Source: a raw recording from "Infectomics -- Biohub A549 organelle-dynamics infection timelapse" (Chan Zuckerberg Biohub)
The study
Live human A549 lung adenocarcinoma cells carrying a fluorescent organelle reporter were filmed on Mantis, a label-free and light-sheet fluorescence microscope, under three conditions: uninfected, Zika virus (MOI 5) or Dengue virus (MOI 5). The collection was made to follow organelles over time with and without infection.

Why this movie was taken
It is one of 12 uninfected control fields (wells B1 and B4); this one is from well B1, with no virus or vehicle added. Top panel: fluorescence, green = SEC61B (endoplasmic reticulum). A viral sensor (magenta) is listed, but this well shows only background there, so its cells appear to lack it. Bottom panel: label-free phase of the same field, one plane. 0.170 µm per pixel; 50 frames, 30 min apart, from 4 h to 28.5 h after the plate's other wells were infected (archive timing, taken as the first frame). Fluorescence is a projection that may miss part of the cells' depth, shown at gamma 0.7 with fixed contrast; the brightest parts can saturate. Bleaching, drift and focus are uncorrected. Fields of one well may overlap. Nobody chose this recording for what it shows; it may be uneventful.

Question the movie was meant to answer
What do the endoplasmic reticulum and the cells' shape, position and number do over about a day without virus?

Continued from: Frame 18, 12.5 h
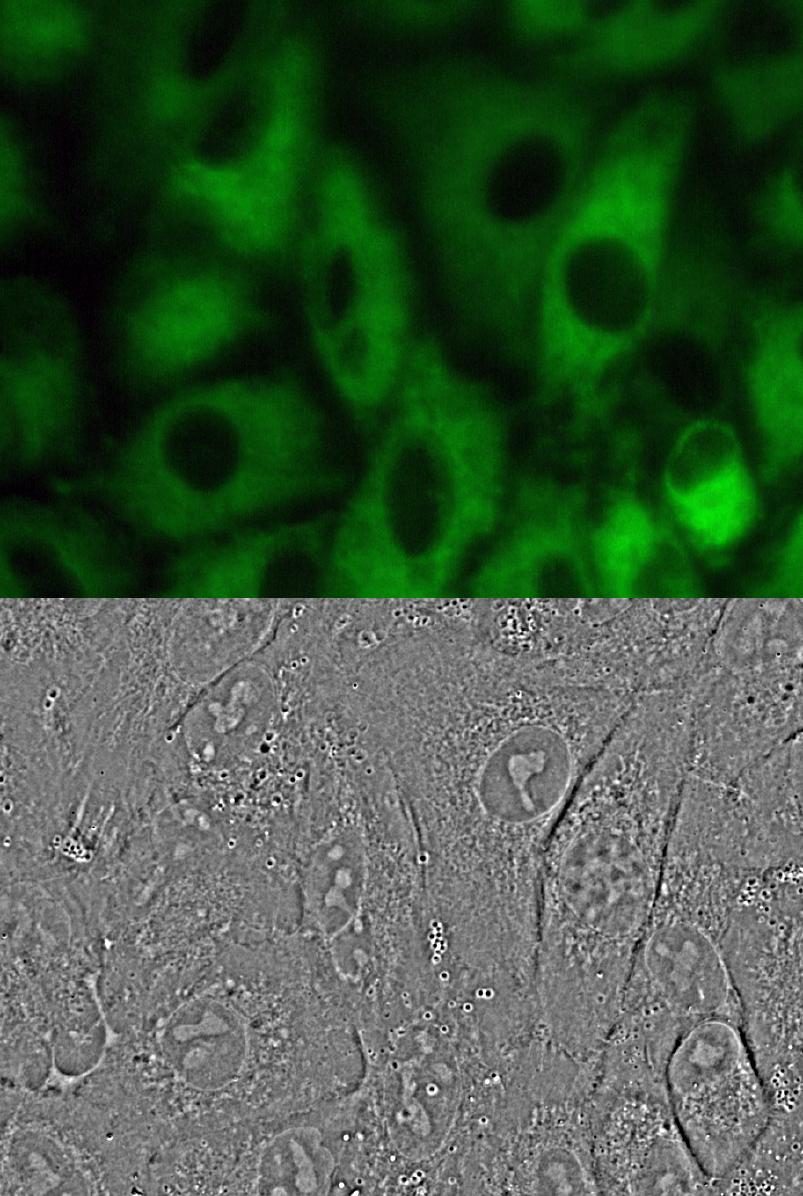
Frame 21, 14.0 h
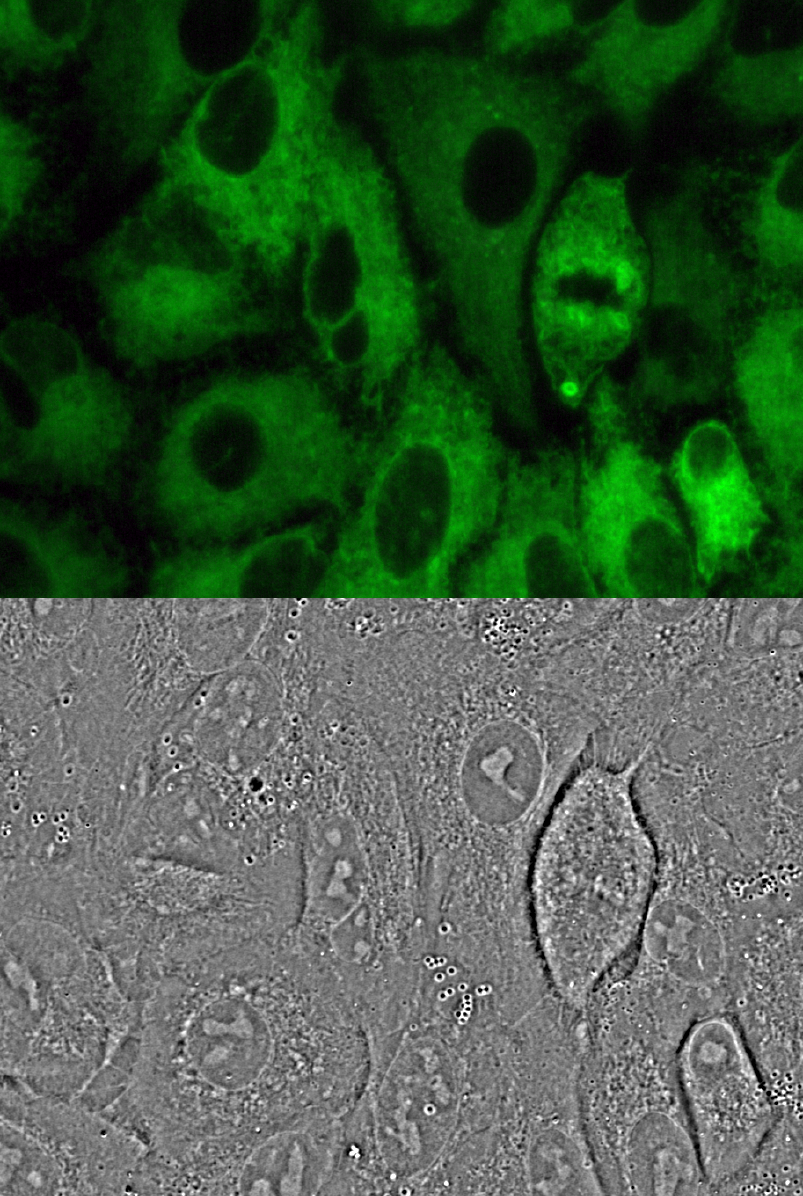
The strongly labelled cell is dividing. Its nucleus stayed mottled in phase but rounded and free of SEC61B up to 13.5 h, when its outline had begun to fade, so prophase was probably brief and most of the earlier mottling need not have been condensed chromosomes. By 14.0 h the nuclear outline is gone and a dark band about 10 µm long and 4 µm thick crosses the cell, best read as chromosomes on a metaphase plate. ER lies densely on both sides but not within it, as in other human cells, where SEC61B-labelled ER packs around a membrane-free zone holding spindle and chromosomes (PMC9066052). Early anaphase is less likely, since I see no two separate chromatin masses.

Envelope breakdown and alignment thus took 30 min or less. The cell also retracted both tips, leaving fibres at one end, and gained a strong phase halo, consistent with cortical actomyosin rounding it up. It stays elongated with the plate across its long axis, so daughters should separate along that axis. The ER ring at its lower tip may be a bleb or vacuole.

The neighbour below broadened its ER toward this cell. The compact cell remains in interphase.

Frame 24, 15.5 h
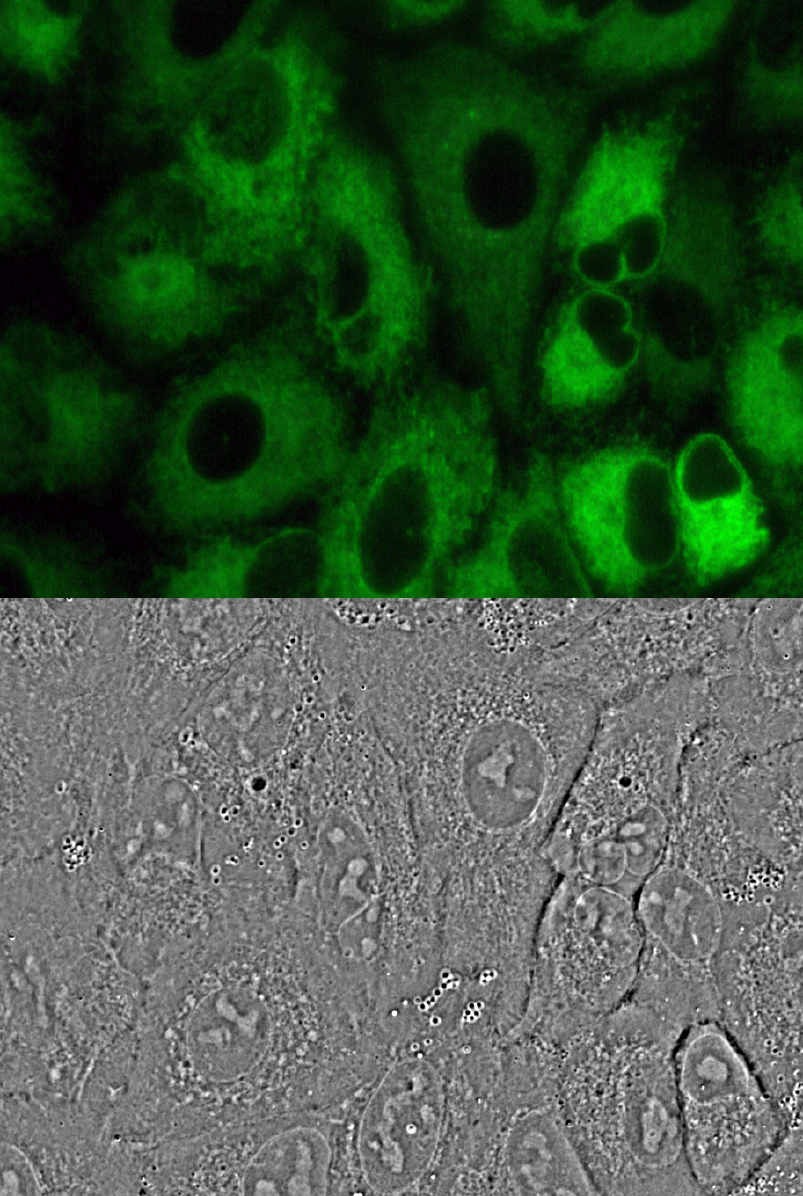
The strongly labelled cell has divided into two daughters that are rebuilding interphase nuclei and respreading. By 14.5 h a full cleft separated them along the predicted long axis, so anaphase and furrow ingression, normally driven by an actomyosin ring, took 30 min or less. SEC61B already surrounded a small dark area in each; by 15.0 h these were larger and largely rimmed, and by 15.5 h phase shows nucleoli. This fits ER membranes wrapping the chromatin, then nuclear import swelling it as rRNA synthesis resumes.

Both nuclei are deeply indented and sit beside the division site, with ER massed on the far side. The upper looks bilobed, though two touching nuclei are possible. The lobes may record the shape of the chromatin disc or pressure from centrosome and ER.

Both daughters lost most of their halo by 15.0 h, and the upper spread toward its earlier retraction tip, suggesting retained adhesions guided it. Whether abscission is complete cannot be seen. The compact cell remains in interphase; its crisper rim and blurred flat neighbours suggest a higher focal plane.

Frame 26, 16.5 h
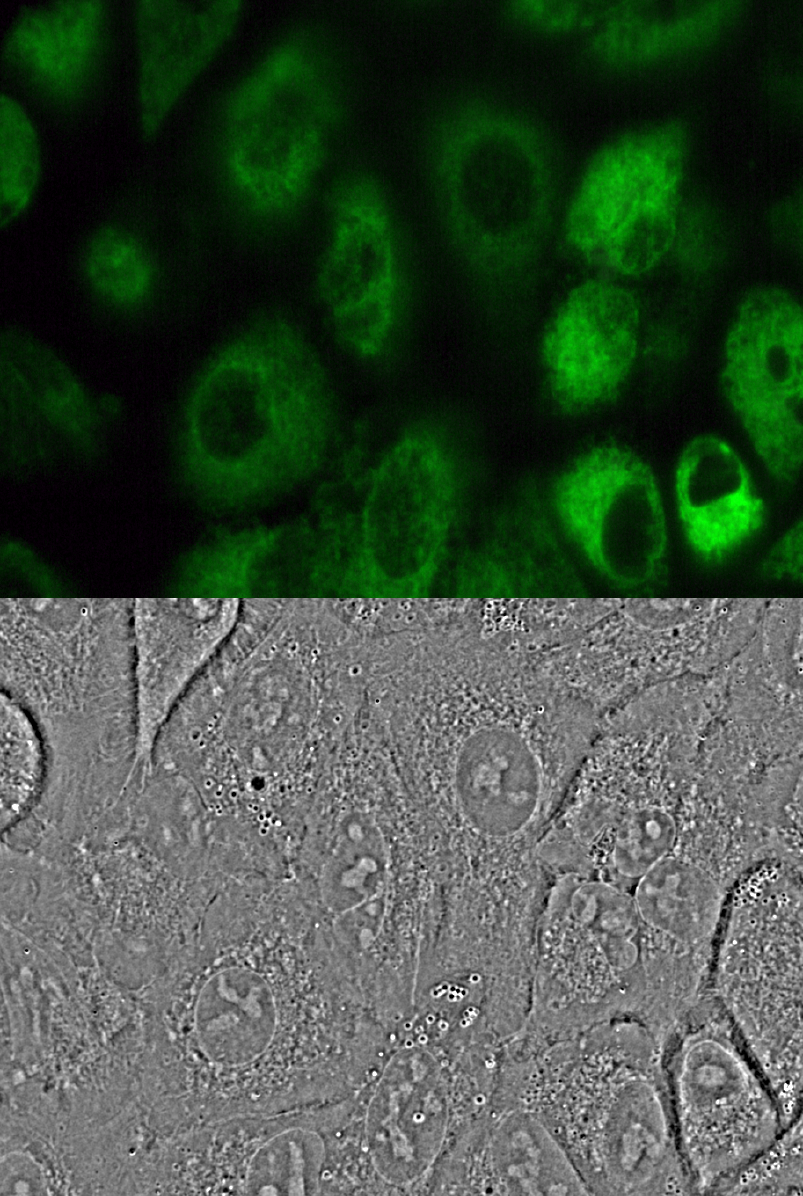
Three cells at the field edges contracted or thickened between 16.0 and 16.5 h. The one at the upper margin drew into a sharp wedge with a tapered tip and fine, probably retraction, fibres along one flank. The left-margin cell now ends in a smooth, rounded border, and the right-margin cell gained a steep edge. Phase shows these as new halos, so the borders are probably taller, as expected when cortical actomyosin tension rises and adhesions release. Mitotic rounding is possible for the wedge and left cell, but ordinary retraction fits too; no condensed chromosomes are visible.

The two daughters kept flattening: each sent an ER-filled tip outward from the division site by 16.0 h, and their halos faded. Their nuclei stay lobed, so these indentations have outlasted the first hour of interphase.

The ER retreat to cell centres at 16.5 h is mostly a higher focal plane, since phase shows the central cells still spread; grainy label over both daughter nuclei is consistent with that. The compact cell remains in interphase.

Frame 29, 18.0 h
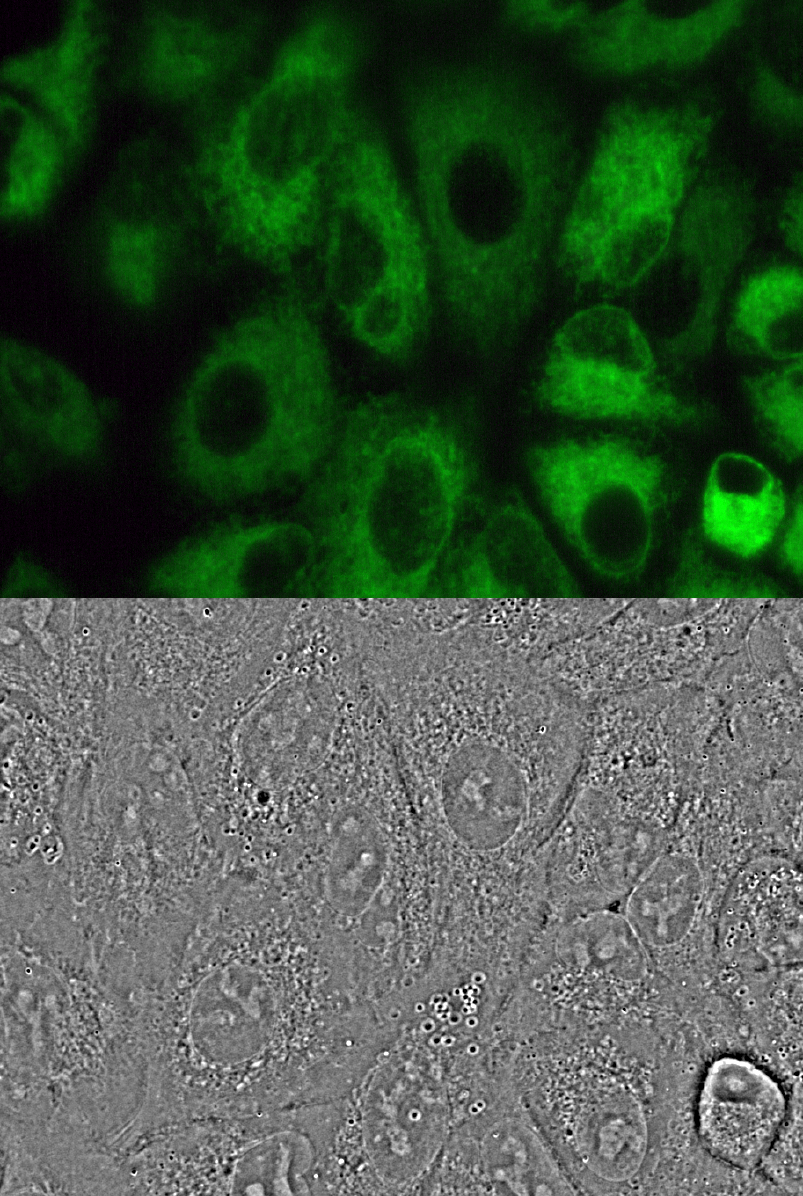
The cell at the right margin has divided, so the steep edge I described at 16.5 h was probably early mitotic rounding. By 17.0 h it was round with a strong phase halo, its ER a thick shell around a dark interior, as expected once ER is cleared from the spindle and chromosomes. By 17.5 h two separate ER bodies had replaced it, and they persist as the halo fades. The field edge hides the chromosomes and part of the furrow.

The left-margin cell probably divided too. It was still round at 17.0 h, with a smaller, bleb-fringed outline; by 17.5 h it had flattened, and by 18.0 h SEC61B rims a small nuclear profile with ER massed to one side, the arrangement of new daughters elsewhere in this field. Any sister lies beyond the edge, so the split itself is not seen. The upper-margin wedge lost its halo without visible condensed chromosomes, and transient retraction fits there.

The compact cell has drawn in its corners and rounded strongly by 18.0 h, yet its SEC61B rim is intact. Loss of adhesion or prophase rounding are both possible, but it has not reached prometaphase.

The lower daughter's nucleus became a smoother dome, still flattened where it faces the ER mass. ER dimming at 17.0 h followed focus and recovered.

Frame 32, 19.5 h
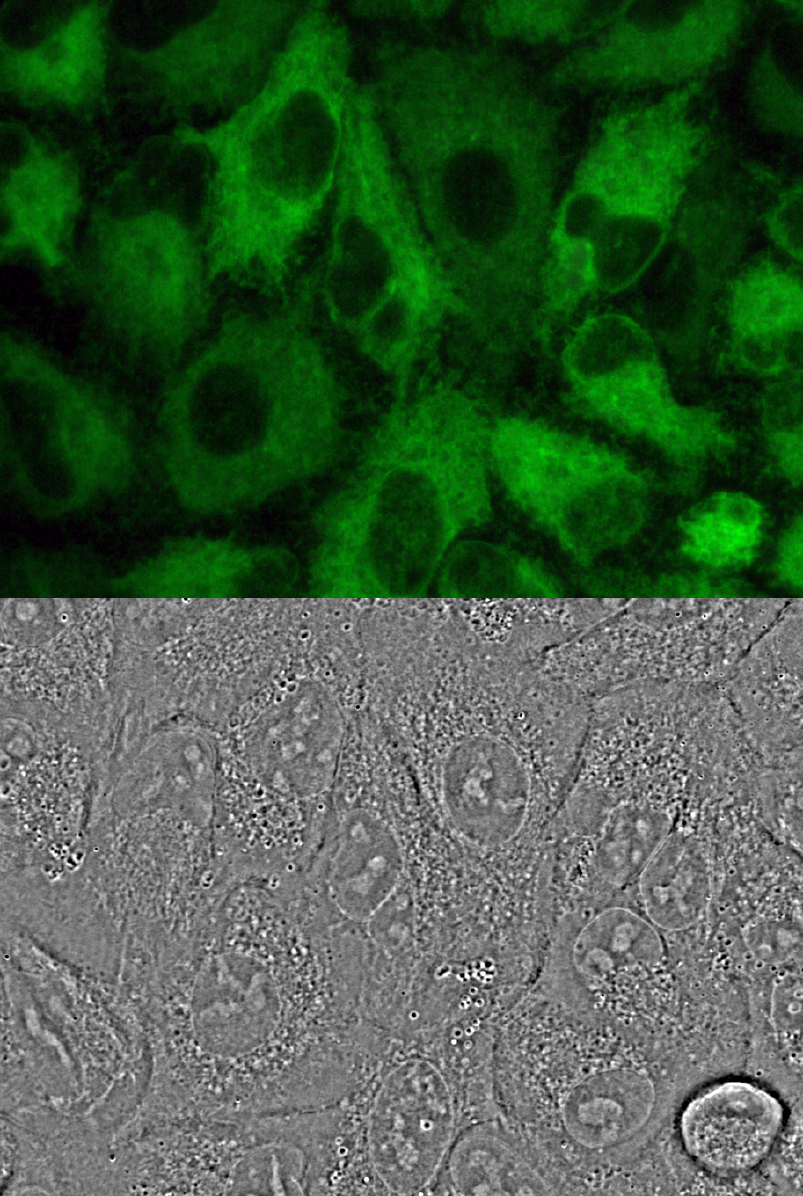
The right-margin daughters are completing their return to interphase: the phase halo around the upper one has gone, and each now appears to have a nucleus with nucleoli, facing its sister.

The lower daughter of the strongly labelled cell is polarising. Its ER mass drew out from 18.5 h into a tail away from the division site, while its nucleus stayed at the opposite end, as expected if microtubules and motors carry ER into a growing protrusion. Its sister's nucleus now reads as one bilobed body rather than two touching nuclei, because the small and large lobes meet around an ER-filled pocket at 19.0 and 19.5 h. That indentation has lasted about 5 h since division.

The compact cell rounded further, with a stronger halo, but still shows a rimmed nuclear profile. The earlier divisions aligned chromosomes within 30 min, so weakened adhesion now looks likelier than prophase. Its ragged ER fringe and the network returning elsewhere mostly reflect a deeper focal plane.

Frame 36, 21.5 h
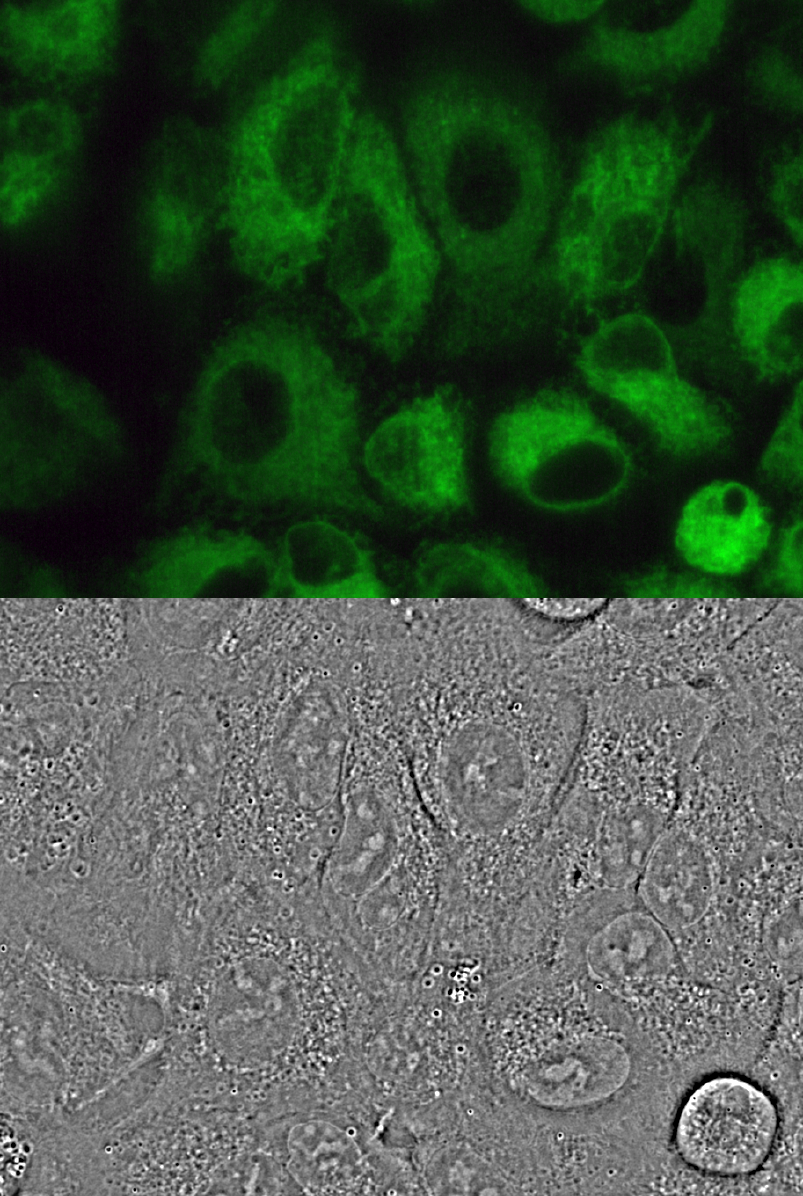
A large, spread cell at the lower margin divided within about an hour. At 20.0 h it still had a SEC61B-rimmed nucleus with nucleoli; by 20.5 h it had rounded and its ER lay around cleared areas with one bright arc, perhaps stacked ER cisternae. Its exact mitotic stage then is unclear. By 21.0 h two flattened daughters had formed, and the upper one's ER outlined a small, irregular nucleus, as expected when envelope rebuilds on still-compact chromatin. By 21.5 h both nuclei were rimmed and larger, with the upper daughter's ER massed to one side, as in earlier divisions. A dark forked structure between them could be a midbody or retraction remnant.

A cell at the upper margin shows a rounded, haloed edge by 21.5 h, possibly entering mitosis.

The compact cell became almost spherical, with dense ER and a small dark hole about 3.5 µm wide. This could be a vacuole, a shrunken nucleus or a slice through its nucleus, so early death is possible but unproven. Peripheral ER dimming at 21.5 h mostly reflects focus.

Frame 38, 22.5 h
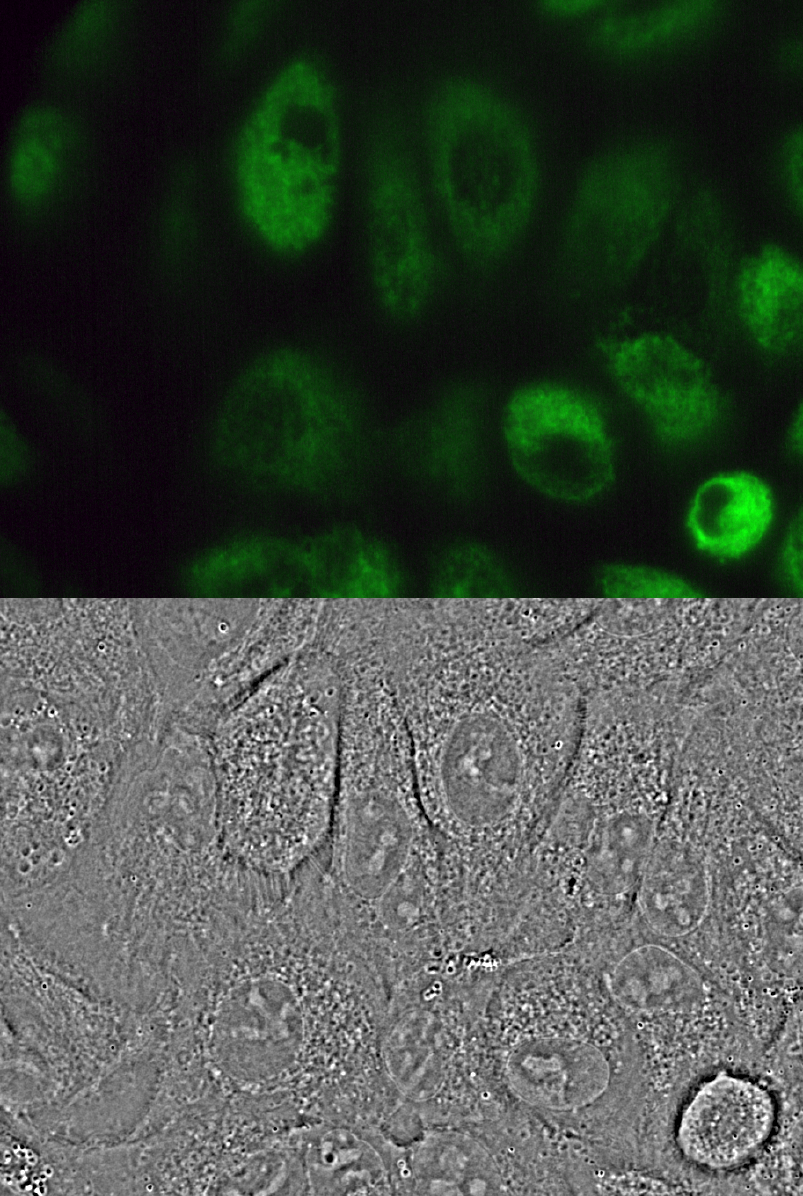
The cell to the left of the double-profiled central cell has probably entered mitosis. At 22.0 h it was still spread, with a visible nucleus; by 22.5 h it had drawn into a steep-sided oval trailing retraction fibres, and phase no longer shows its nuclear outline. Its ER now fills the oval around an off-centre, ragged dark pocket about 7 µm wide. Prometaphase fits, with CDK1 opening the envelope while cortical actomyosin rounds the cell, but chromosomes are not resolved, and a higher focal plane could instead be cutting the nucleus's top.

The compact cell blebbed around its edge by 22.0 h, then became smoother. Blebs form where actomyosin pressure detaches membrane from cortex; apoptosis or poor adhesion could cause this, and their decline argues against rapid breakup. Its dark pocket now measures roughly 6 by 8 µm behind a SEC61B rim, so the small hole at 21.5 h was probably a slice through an intact nucleus.

The upper-margin cell lost its halo; any division there lies out of view.

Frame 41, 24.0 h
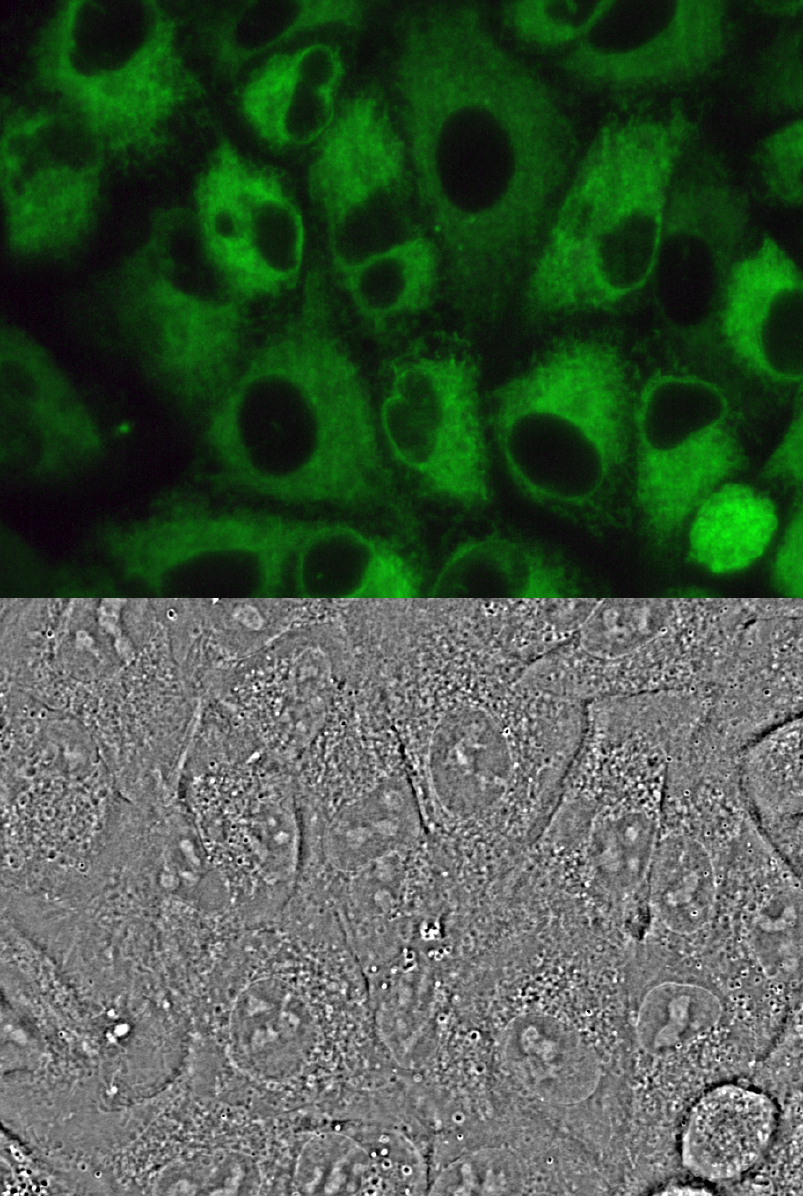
The cell I suspected of mitosis at 22.5 h has divided, so its ragged dark pocket was probably condensed chromosomes. By 23.0 h two round daughters stood along its long axis, with bubbly phase surfaces suggesting blebbing as the actomyosin cortex constricted the cell. By 23.5 h they had flattened and ER surrounded small nuclei, which were larger and crisply rimmed by 24.0 h. The upper nucleus has two joined lobes; the lower daughter has a separate rimmed hole about 3.5 µm wide, which could be a micronucleus from a lagging chromosome, a lobe joined out of plane, or a vacuole.

The compact cell stays round. Its dark nuclear profile disappears when flat neighbours come into focus, so its nucleus probably sits high above the ER; this does not show envelope breakdown. The wider return of ER network and sharp nuclear rims is also mostly deeper focus.

At the right margin, a rounded, haloed border appeared by 23.5 h and broadened, perhaps another cell rounding for mitosis.

